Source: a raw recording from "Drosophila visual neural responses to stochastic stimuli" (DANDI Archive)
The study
The authors alter ion channel expression in single neuron types of the fly motion-detection circuit and ask how the timing of excitatory and inhibitory inputs sets the speed tuning of motion detection. T4 cells, which detect moving light edges, receive excitation from Mi1 and Tm3 and inhibition from Mi4 and CT1.

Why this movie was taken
It is one of many recordings of neuron responses to visual stimuli, made in control and manipulated flies; it was not chosen for what it shows and may be uneventful. A living female Drosophila carries RNAi against the calcium channel cacophony in Mi1, while Tm3 neurons in the optic lobe express GCaMP6f (brighter when calcium rises). Two-photon imaging, 930 nm excitation; one grey fluorescence panel. The clip is a 0 to 59.69 s excerpt (195 frames, about 0.31 s apart, each averaging 4 raw frames), so faster changes are blurred. Times assume 13 Hz; the series header says 3 Hz, taken to be an error. Visual stimuli were used in the session, but what was shown in this clip is not stored. Horizontal stripes or uniform flicker are probably stray stimulus light. Frames appear already motion-corrected, which can leave black margins and jumps; bleaching is uncorrected. Contrast is fixed; light smoothing was applied. Scale and orientation are unknown.

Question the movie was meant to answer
How does calcium in Tm3 neurons vary over time during visual stimulation when cacophony is targeted by RNAi in Mi1?

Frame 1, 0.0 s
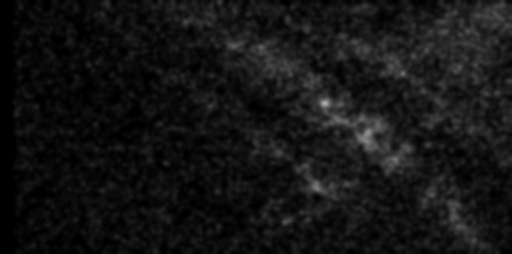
The system is the fly's ON motion pathway, viewed through Tm3, a columnar neuron repeated across the visual map. Other work shows that photoreceptors drive the lamina cell L1, whose glutamate inhibits its targets, so Tm3 depolarizes when light increases. Calcium then enters its arbors and terminals, and it releases acetylcholine onto T4 dendrites in medulla layer M10. Mi1 provides a parallel excitatory input to T4 and, according to connectomes, also contacts Tm3.

Cacophony is the pore-forming subunit of the main presynaptic calcium channel, so RNAi in Mi1 should weaken or reshape Mi1 output while leaving Tm3's own channels intact. Tm3 calcium therefore tests whether the manipulation spreads to a neighbouring input or stays confined to Mi1.

At this moment Tm3 arbors show low, uneven GCaMP6f fluorescence. A patchy oblique band holds the brightest varicosities, with fainter roughly parallel strips on either side, as expected for arbors stratified in neuropil layers; which layers these are is uncertain. The brighter spots could be terminals with higher calcium, but denser arbors, stronger expression or photon noise would look the same. One frame cannot separate rest from response, so this serves only as a reference.

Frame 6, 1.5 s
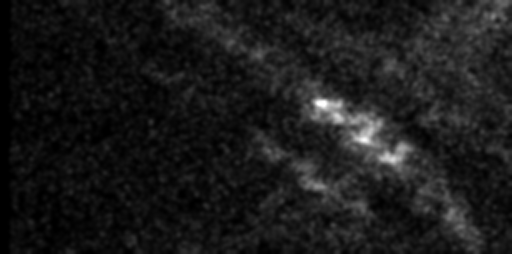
Tm3 calcium is probably rising in a restricted group of arbors. Varicosities along the middle stretch of the brightest layer gain GCaMP6f fluorescence between 0.3 and 0.6 s, dip partly at 1.2 s, and reach about twice their starting level at 1.5 s. The same varicosities recur from frame to frame, so photon noise alone cannot explain them.

The strip beside this layer brightens in step from 0.6 s. Its arbors are dimmer, but their proportional gain is comparable, so the same columns are probably active in two layers. One outer stretch of the main layer does not rise and the other gains only modestly. Because Tm3 columns tile visual space, one explanation is that brightening in part of the visual field depolarized these columns, opening Tm3's own voltage-gated calcium channels and preparing the terminals to release acetylcholine.

Small movements in depth could also bring denser arbors into focus. Without stimulus timing or a control fly, the rise shows neither a light response nor an effect of Mi1 RNAi.

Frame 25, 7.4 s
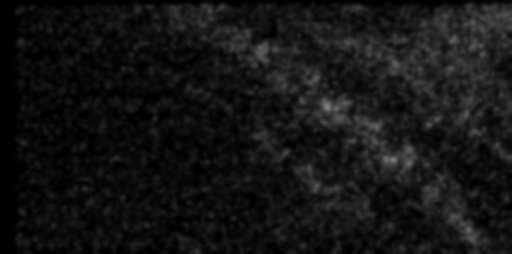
Tm3 calcium stays raised for several seconds, then returns toward its starting level. It is not a smooth plateau: the middle columns and their partners in the neighbouring strip peak together near 2 s, again near 4.5 s and again near 5.5 to 6.2 s, with dips at 2.8 to 3.1 and 4.9 to 5.2 s. The far end of the main layer joins most strongly at 2.5 s. These shared rises favour repeated or fluctuating depolarization of the same columns in two layers.

The whole episode lasts much longer than GCaMP6f's decay of a few hundred milliseconds, so calcium entry was probably renewed several times. At 6.2 to 6.5 s most of the group is falling while a varicosity beside the cluster opposite the far end brightens; the outer stretch next to it brightens too, so a depth shift is as likely as a neighbouring column driven later. By 7.4 s all are dim, as expected if Tm3 repolarizes, its calcium channels close and pumps clear calcium.

Diffuse fluorescence elsewhere persists, arguing against a general signal loss, and a similar sideways shift at 3.4 s left the arbors bright. Depth drift remains possible. Tm3 can apparently still change its calcium despite Mi1 RNAi, but normality cannot be judged.

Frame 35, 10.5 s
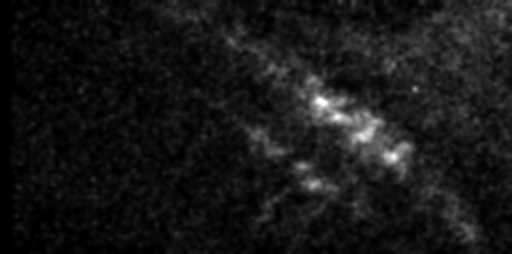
Tm3 calcium rises a second time, in two stages. The arbors stay near rest through 8.3 s. At 8.6 to 8.9 s the central cluster of the main layer and the one opposite the far end gain calcium with their partners in the neighbouring strip, then fluctuate, dipping at 9.2 and 9.8 s. The cluster nearest the far end and the second-strip group across from it stay near rest until 10.2 s. At 10.5 s that cluster joins abruptly and all three are strongly active.

Neighbouring columns can therefore be driven about 2 s apart, while arbors facing each other across the two layers keep the same time course. That pairing strengthens the idea that each column has an arbor in both layers. The dips may mean that drive fluctuates, letting calcium clear briefly before entry resumes. Faint row stripes, probably stray stimulus light, are present during the weak stage and vanish at 10.5 s, so a change of visual stimulus may trigger the full response.

Outer parts of the main layer and the diffuse fluorescence do not rise likewise, so a general signal gain is unlikely. Thin neurites beside the second strip become visible; they may be filling with calcium or entering focus. Two episodes do not establish a rhythm or an effect of Mi1 RNAi.

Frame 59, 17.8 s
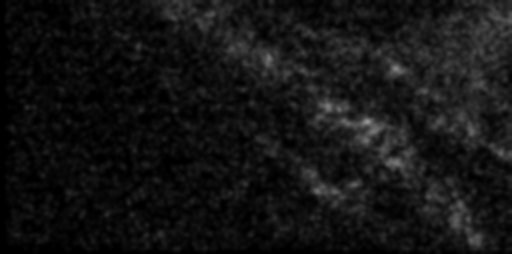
The second Tm3 calcium episode persists, then subsides in stages. The middle columns of the main layer stay high through about 13.5 s, drop by 14.2 s, recover partly at 14.5 to 14.8 s, and then decline to low levels by 17.8 s. The cluster nearest the far end loses calcium first, while the opposite one holds until about 15.4 s. This decline is far slower than GCaMP6f's decay, so weaker or intermittent depolarization probably kept admitting calcium before clearance won.

The far end of the main layer begins to rise at 10.8 s, within a sample of the cluster next to it, and stays bright to 14.8 s, so it shows no resolved delay but outlasts the middle. A thin neurite crossing the layer there appears only at times, so a shift in depth could contribute.

One group in the second strip dims at 11.7 s but is bright again by 12.3 s, so the two layers keep broadly the same time course. At 16.9 s the opposite outer end of the main layer brightens to about twice its usual level for roughly a second while the active columns fade; a different column may be driven then, or the plane may shift. Faint stray-light stripes return from about 15.7 s, as calcium declines. Two episodes of roughly similar length fit repeated stimulation, but cannot reveal an Mi1 RNAi effect.

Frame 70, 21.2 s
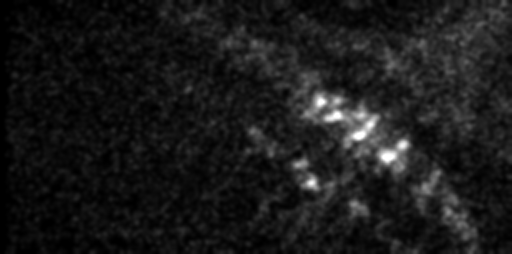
Tm3 calcium surges a third time. After a small, brief rise in the central cluster and the one nearest the far end at 18.2 to 18.8 s, the columns reach their lowest level at 20.0 s. Varicosities in the middle of the main layer and in the second strip begin brightening together by 20.6 s and are much brighter by 21.2 s, when another second-strip group joins. This again favours one depolarization reaching two arbor layers of the same columns.

The active arbors now stand out as about three clusters along the main layer, with a similar number in the second strip; these may be neighbouring columns. Thin neurites beside the second strip reappear as calcium rises, as at 10.5 s. That recurrence makes calcium filling more likely, although movement in depth that follows the stimulus or behaviour could mimic it.

The opposite outer stretch does not rise and the diffuse fluorescence gains only about a fifth, so the drive is mostly local. The steps at which all three clusters become strongly active, near 0.6 to 0.9, 10.5 and 21.2 s, are about 10 s apart, and the stray-light stripes have again just faded. A repeating visual stimulus is therefore a good explanation, though its content and any Mi1 RNAi effect remain unknown.

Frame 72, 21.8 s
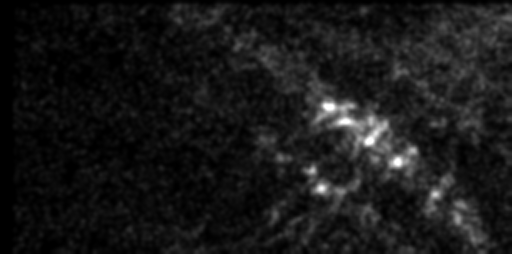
Tm3 calcium holds near its peak in the third episode, about a second after onset. The central cluster, the one opposite the far end and the brightest second-strip varicosities stay high, so calcium entry is probably still balancing clearance there, which implies continued depolarization. The cluster nearest the far end has already lost about a quarter of its fluorescence by 21.8 s. The near part of the far end rose together with the middle at 21.2 s and peaked at 21.5 s, so it shows no resolved delay and is probably driven at nearly the same time.

A thin process now curves from the second strip toward the main layer, and the neurites beyond that strip sharpen. If continuous, it could be a Tm3 axon linking its two arbor layers, but a gap remains. Tissue movement blurs these neurites at 21.5 s, yet the total fluorescence where they lie stays raised from 21.2 to 21.8 s. That fits calcium filling, with focus deciding how sharply they appear.

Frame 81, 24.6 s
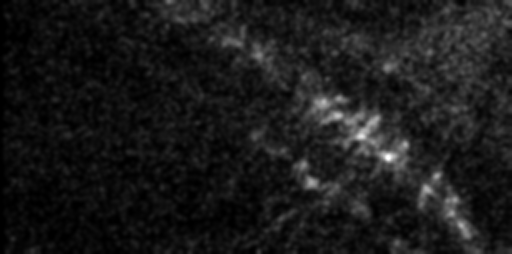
Tm3 calcium falls part of the way from its third peak but stays raised about 4 s after onset, so depolarization has probably weakened without ending. The middle clusters of the main layer dim by 22.8 s, and the second strip dims with them. Both then hold an intermediate level until 24.0 s, when all three clusters and the second strip brighten. The arbors are smeared then, but smearing spreads signal rather than adding it, so renewed calcium entry or a depth change probably contributes. By 24.6 s the brightest varicosity lies in the cluster nearest the far end, whereas the opposite cluster led at 22.2 s; drive may be shifting across neighbouring columns.

The far-end arbors fade to about 23.1 s and are bright again at 24.6 s, when the middle is dimmer, so they follow their own course: neighbouring columns may be driven separately, or the plane may have moved. The neurites beyond the second strip look sharper at 24.6 s without gaining total fluorescence, so that change is mainly focus. The curved process fades by 22.2 s and does not clearly return, so it remains unproven as an axon linking the two layers.

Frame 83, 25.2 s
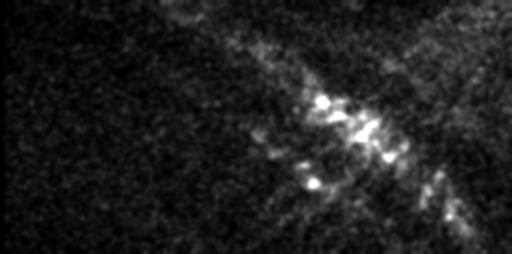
Tm3 calcium surges again before the third episode has cleared, so the same columns are probably depolarized anew from an intermediate level. The arbors change little at 24.9 s, apart from a modest gain in the cluster nearest the far end. By 25.2 s the other two clusters of the main layer jump by about 60%, together with the brightest second-strip varicosities. A rise within about one sample suits fast calcium entry through voltage-gated channels, and its appearance in both layers again favours a shared drive. The active columns can evidently be re-excited without first resting, as fluctuating input would require.

The gain is graded: the near part of the far end rises by about a third, its outer part does not, the neurites beyond the second strip brighten with the columns, and the diffuse fluorescence gains about a sixth. A sharper or steadier view of the tissue may therefore exaggerate the surge. The curved process reappears, correcting my doubt that it returned, but its link to the main layer is still unproven, as is any effect of Mi1 RNAi.

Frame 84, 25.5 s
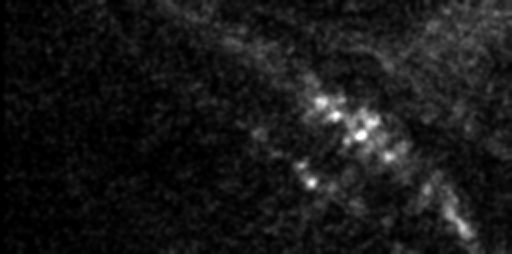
Tm3 calcium drops back in the columns that surged one sample ago, so any renewed depolarization was probably brief, though a change of focal depth may explain part of the fall. All three middle clusters of the main layer lose about a third of their fluorescence by 25.5 s, as does the brightest second-strip varicosity, yet each stays raised, so calcium entry has probably not ended. A loss this large within 0.3 s is about as fast as GCaMP6f can report falling calcium.

The near part of the far end falls by a similar fraction and its outer part dims less, while the diffuse fluorescence barely changes, so the loss is concentrated in the Tm3 arbors. The arbors also change form: fused patches in the middle clusters resolve into separate varicosities and the curved process fades. Calcium clearance alone would dim the same shapes, so the plane has probably moved a little as well. A single bright sample cannot separate a brief pulse from focus, and sustained intermediate calcium is the safer conclusion.

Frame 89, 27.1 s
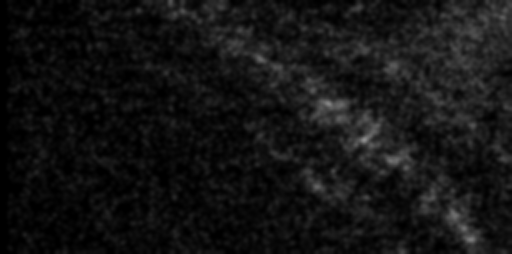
Tm3 calcium now falls close to its resting level, ending the third episode about 6 s after onset. The middle clusters stay raised through 26.2 s, when the one nearest the far end briefly brightens. All three then drop sharply by 26.5 s and are dim by 27.1 s, along with the second-strip varicosities. Calcium entry has probably stopped or become weak as Tm3 repolarizes, leaving pumps to clear what remains; transmitter release onto T4 should fall too, though it is not measured here.

The far-end arbors fall at the same time, from clearly raised to near their own resting level, so their drive probably ends together with that of the middle columns. Tissue movement smears the arbors at 26.5 s, so the steepest step is partly optical. By 27.1 s the shapes have returned but the fluorescence has not, and diffuse fluorescence has lost only about a quarter while the middle columns have lost more than half, which argues for a real calcium loss in the arbors. Stray-light stripes reappear at 26.5 s. The first episode had a similar length, so a visual stimulus of fixed duration is plausible, but this does not test the Mi1 RNAi.

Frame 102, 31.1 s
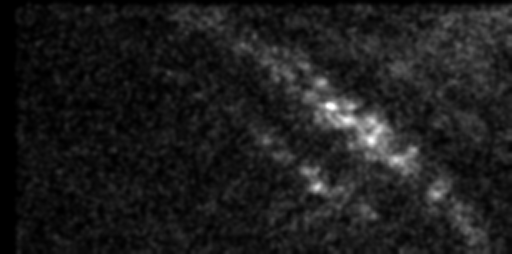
Tm3 calcium rises in a brief burst and then, about 2 s later, surges more widely. The arbors stay near rest through 28.3 s, apart from a small rise in the cluster nearest the far end at 28.0 s. By 28.9 s, the other two clusters of the main layer and the brightest second-strip varicosities are bright, while the cluster nearest the far end gains little. All are falling by 29.8 s and nearly at rest by 30.5 s, so calcium entry stopped soon and clearance dominated. Restriction to two of three neighbouring columns argues for local drive, although fine neurites seen at 28.9 s suggest that focus adds to it.

By 31.1 s calcium surges again, this time in all three clusters, the second strip and a varicosity toward the far end, so this drive reached more columns. It comes about 10 s after the surge at 21.2 s, as that one followed 10.5 s, and the stray-light stripes have again just disappeared. A visual cycle of about 10 s therefore fits the strong surges. The weaker burst before it resembles the partial activation at 8.6 to 9.8 s and could be weak visual input or spontaneous activity. Any Mi1 RNAi effect remains unknown.

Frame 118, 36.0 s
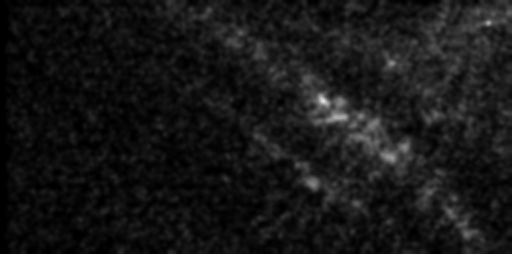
Tm3 calcium stays high for about 4 to 5 s after the surge at 31.1 s, then falls, so these columns were probably held depolarized, or driven repeatedly, rather than pulsed once. All three middle clusters dip together at 31.7 to 32.0 s, with the brightest second-strip varicosity, and recover by 32.3 to 33.2 s, so calcium probably fell briefly before entry resumed. They reach their highest level of the episode at 34.8 s. The far-end varicosity that joined at 31.1 s is already gone by 31.4 s; its drive was briefer, or it left the plane.

From 35.1 to 35.7 s the three clusters remain raised and lose calcium by similar fractions. The central cluster looks more diffuse then, but its total fluorescence has not fallen more than its neighbours', so its change of form is probably focus or movement. By 36.0 s all three clusters and the second strip are dimmer, though still above rest, and the cluster opposite the far end holds best. Diffuse fluorescence and the far-end arbors remain visible, which favours a local calcium decline as Tm3 repolarizes. Any Mi1 RNAi effect remains untested.

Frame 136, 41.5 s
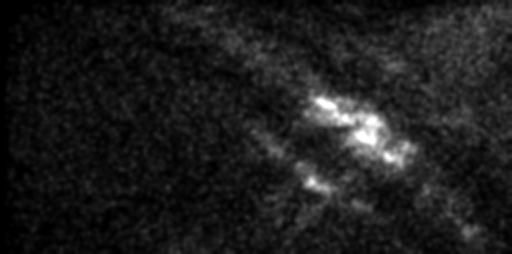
Tm3 calcium returns nearly to rest and then surges strongly, so these columns are probably driven again after several seconds of weak input. The middle clusters are dim by 36.9 s. At 37.8 s the cluster opposite the far end brightens almost alone, together with the second-strip group across from it, then fades by 38.8 s. The layer is smeared then, but movement would not add signal to one column in both layers, so a small local depolarization is likely.

The new rise starts elsewhere: at 40.3 to 40.6 s the central cluster and the one nearest the far end gain calcium with the two second-strip groups facing them, while the opposite cluster is still dim. By 41.5 s all three are very bright. Neighbouring columns thus seem to receive separately timed drive, as retinotopic input would predict, and each cluster rises with its own partner across the gap, so the pairs probably belong to single columns.

The surge comes about 10 s after the one at 31.1 s, and the stray-light stripes again end just before it, so it is probably locked to a repeated visual stimulus. The outer main layer barely changes and diffuse fluorescence rises much less than the columns, arguing against a general gain. Tm3 can still respond strongly late in the clip, but any Mi1 RNAi effect remains untested.

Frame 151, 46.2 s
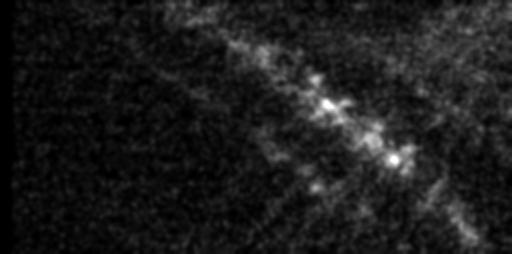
Tm3 calcium dips soon after its surge, recovers and fluctuates at a high level for about 3 s, then falls again, so these columns are probably receiving renewed input rather than decaying from one pulse. By 42.5 s all three middle clusters have lost fluorescence, the central one most, along with their second-strip partner. The central cluster is recovering by 43.1 s, and the columns then peak near 43.7, 44.6 and 45.5 s with dips about a second apart, in both layers. Such peaks imply repeated calcium entry. By 46.2 s the central cluster and the second-strip varicosity have dimmed most, while the brightest varicosity nearest the far end persists, so drive or clearance probably differs between columns.

The far-end arbors climb from about 42.8 s and are brightest at 44.3 to 45.5 s, when the middle clusters also reach their highest level, so they are probably driven with the middle rather than after it. The opposite outer stretch and fine neurites become clearer too, so a depth shift probably contributes. Because both outer stretches remain visible as the middle falls, signal loss alone cannot explain the decline. The Mi1 RNAi effect remains untested.

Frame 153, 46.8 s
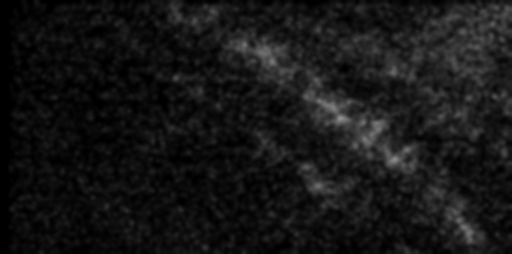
Tm3 calcium falls almost to rest within about 0.6 s, so calcium entry has probably stopped or become very weak and clearance now dominates. The two clusters that were still bright at 46.2 s, including the varicosity nearest the far end, lose fluorescence in two successive steps. The central cluster, already dimmer, has less to lose. By 46.8 s all three are similarly dim, so their uneven decline looks more like drive ending at slightly different times than a lasting difference in clearance between columns. The speed is close to GCaMP6f's own decay, unlike the slow, staged fall of the second episode.

The second-strip varicosity dims less and stays visible. The outer stretch opposite the far end dips, then recovers while the middle keeps falling, which supports a local calcium loss. Fine neurites fade and the middle arbors blur, however, so movement or a depth shift probably steepens the drop. The cause of repolarization and any Mi1 RNAi effect remain untested.

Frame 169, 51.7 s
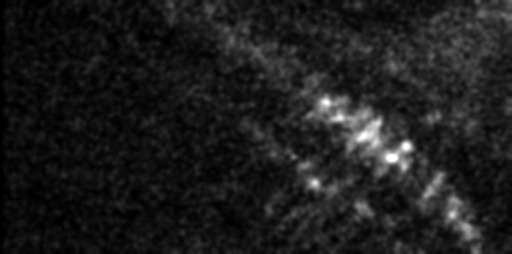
Tm3 calcium flickers in two brief bursts and then surges, so the same columns are probably depolarized weakly before being driven fully again. The first burst builds at 47.7 s and peaks at 48.0 s, mainly in the central cluster, the one opposite the far end and the second strip; it is gone by 48.9 s. The second, at 49.5 s, reaches all three clusters for about two samples and has cleared by 50.2 s. In both, the outer main layer brightens as well, so focus may add to them, but the middle columns gain far more. Such quick returns suggest short calcium entry followed by clearance.

Calcium is low again at 50.8 s, then all three middle clusters and the second-strip varicosities are bright by 51.7 s, the cluster opposite the far end least. Such a steep rise suits renewed entry through Tm3's voltage-gated channels, and its strength shows that recruitment has not obviously run down. It comes about 10 s after the surge at 41.5 s, and stray-light stripes present during the quiet period vanish at 51.4 s, so a repeated visual stimulus is the likely trigger.

The far-end arbors rise without a resolved delay. A thin neurite again crosses the layer beside them, and fine neurites reappear beyond the second strip, so a depth shift may contribute. The opposite outer stretch and diffuse fluorescence do not rise likewise, arguing against a general gain. Any Mi1 RNAi effect remains untested.

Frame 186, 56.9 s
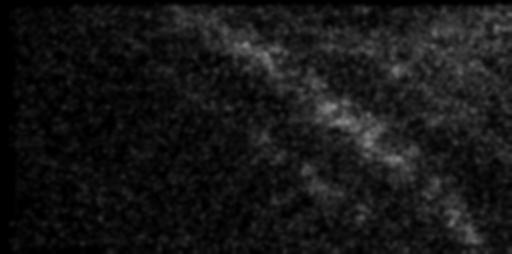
Tm3 holds its calcium high for about 5 s and then drops nearly to rest, so these columns were probably kept depolarized until their drive ended. All three middle clusters of the main layer and the brightest second-strip varicosity stay raised from 51.7 to 56.0 s, with a shared dip at 53.2 s, long enough that calcium entry must have continued or been renewed. The balance shifts meanwhile: the cluster nearest the far end peaks at 52.0 s and has lost about 40% of its fluorescence by 56.0 s, while the opposite one climbs to its maximum at 54.8 s and stays strong. In the second episode the cluster nearest the far end also faded first, so drive may sweep along the columns in a consistent order, although a fixed difference in clearance or adaptation would look similar.

By 56.9 s both layers are dim together, as a shared repolarization predicts, and the stray-light stripes have just returned. The tissue has shifted and looks blurred, which may exaggerate the fall, yet the outer stretch opposite the far end is as bright as before, supporting a local calcium loss. The far-end arbors rise and fall within the plateau, strongest when the crossing neurite is in view, so focus probably contributes there. Any Mi1 RNAi effect remains untested.

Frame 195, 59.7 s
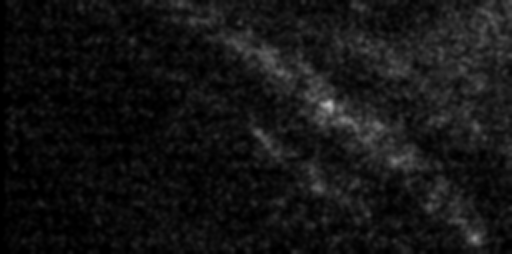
Tm3 calcium settles to rest, so the last long depolarization has ended. At 57.2 s the middle clusters and the second-strip varicosity look sharper, but their total fluorescence is almost unchanged from 56.9 s, so focus has improved without a calcium rebound. The same arbors then dim a little further through 57.5 to 57.8 s and stay low to 58.8 s, as expected once calcium entry stops and clearance dominates.

At 59.1 to 59.4 s the cluster opposite the far end brightens again, and the second-strip group across from it rises with it, while the cluster nearest the far end and its partner stay dim. This is probably weak local input to one column, like the burst at 37.8 s, although a neurite sharpens nearby and focus may add to it. It is fading by 59.7 s.

Over the clip, these Tm3 columns were strongly recruited about every 10 s, each time as stray-light stripes ended, with weaker and less regular bursts between and no obvious rundown, despite Mi1 RNAi. That rhythm makes a repeated visual stimulus the likely cause. Whether the responses are normal needs the stimulus record and control flies.

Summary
Tm3 is a columnar neuron of the ON motion pathway. Known wiring: light increments relieve L1's glutamatergic inhibition, Tm3 depolarizes, calcium enters its terminals, and acetylcholine excites T4. Mi1, targeted here by cacophony RNAi, excites T4 in parallel and contacts Tm3.

In this movie, Tm3 calcium begins low (0.0 s) and rises repeatedly in about three neighbouring clusters of the main arbor layer, each with a partner in a second strip. Strong episodes span roughly 0.5-6.8, 10.5-17, 20.6-27, 31-36.3, 41-46.8 and 51.5-57 s, so they recur about every 10 s, and within each one calcium fluctuates. Weaker activity falls between them, near 8.6-9.5, 18.5, 28.9, 37.8, 48.0, 49.5 and 59.4 s, often in only some columns. Faint row stripes, probably stray stimulus light, alternate with the strong episodes: they stop within about 0.6 s before calcium rises and return around the time it falls. Diffuse fluorescence rises much less and one outer stretch hardly at all, which favours local drive over general gain. Calcium ends near rest (59.7 s), with no obvious rundown. Tissue movement and focal shifts reshape the arbors, so single-sample steps, such as 25.2-25.5 s, are uncertain.

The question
The movie answers it partly. With cacophony targeted in Mi1, Tm3 calcium still rises strongly, to roughly two to three times its resting fluorescence in the active columns, within about 0.3-1 s, stays raised for about 5 s and returns near rest, on a cycle of about 10 s. Low calcium at 0.0, 20.0, 50.8 and 59.7 s contrasts with high calcium at 10.5, 21.2, 41.5 and 51.7 s. The regular cycle and its relation to the stripes make these responses very probably visual, although the stimulus itself is not recorded. A control Tm3 recording from the same dataset shows the same cycle of about 10 s, high for about 5 s, so Tm3 keeps a substantial, similarly timed response. With one control fly, a different imaging plane and no measure of knockdown, I cannot say whether its size or finer kinetics are altered. Frame averaging hides faster changes.

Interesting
First, the calcium episodes outlast GCaMP6f decay, although Tm3's responses to a light step are described as transient (PMC12672718). The control recording also stays high for about 5 s, so Mi1 RNAi is not needed to explain this; a changing stimulus that re-excites Tm3 fits the repeated peaks within each episode. I am confident of the cycle, less of the stimulus. Single light steps with logged timing, in control and RNAi flies, would test it.

Second, neighbouring columns are timed separately. The cluster nearest the far end joins about 2 s after the others at 10.5 s, but at 40.3-40.6 s it and the central cluster rise before the opposite one, which is active almost alone at 37.8 s. Each cluster rises with its own second-strip partner, so the pairs are probably the two arbors of single columns. This suggests retinotopic input. Confidence is moderate because focus varies. Receptive-field mapping of each cluster would test it.

Third, weak bursts occur in the quiet half of the cycle, sometimes in one or two columns. They could be responses to weaker visual input, spontaneous activity, or altered input from Mi1. The control recording shows only small bumps then, but pooled over many columns, so confidence is low. Single-column traces from several control and RNAi flies, with a calcium-independent marker to correct for motion, would decide.

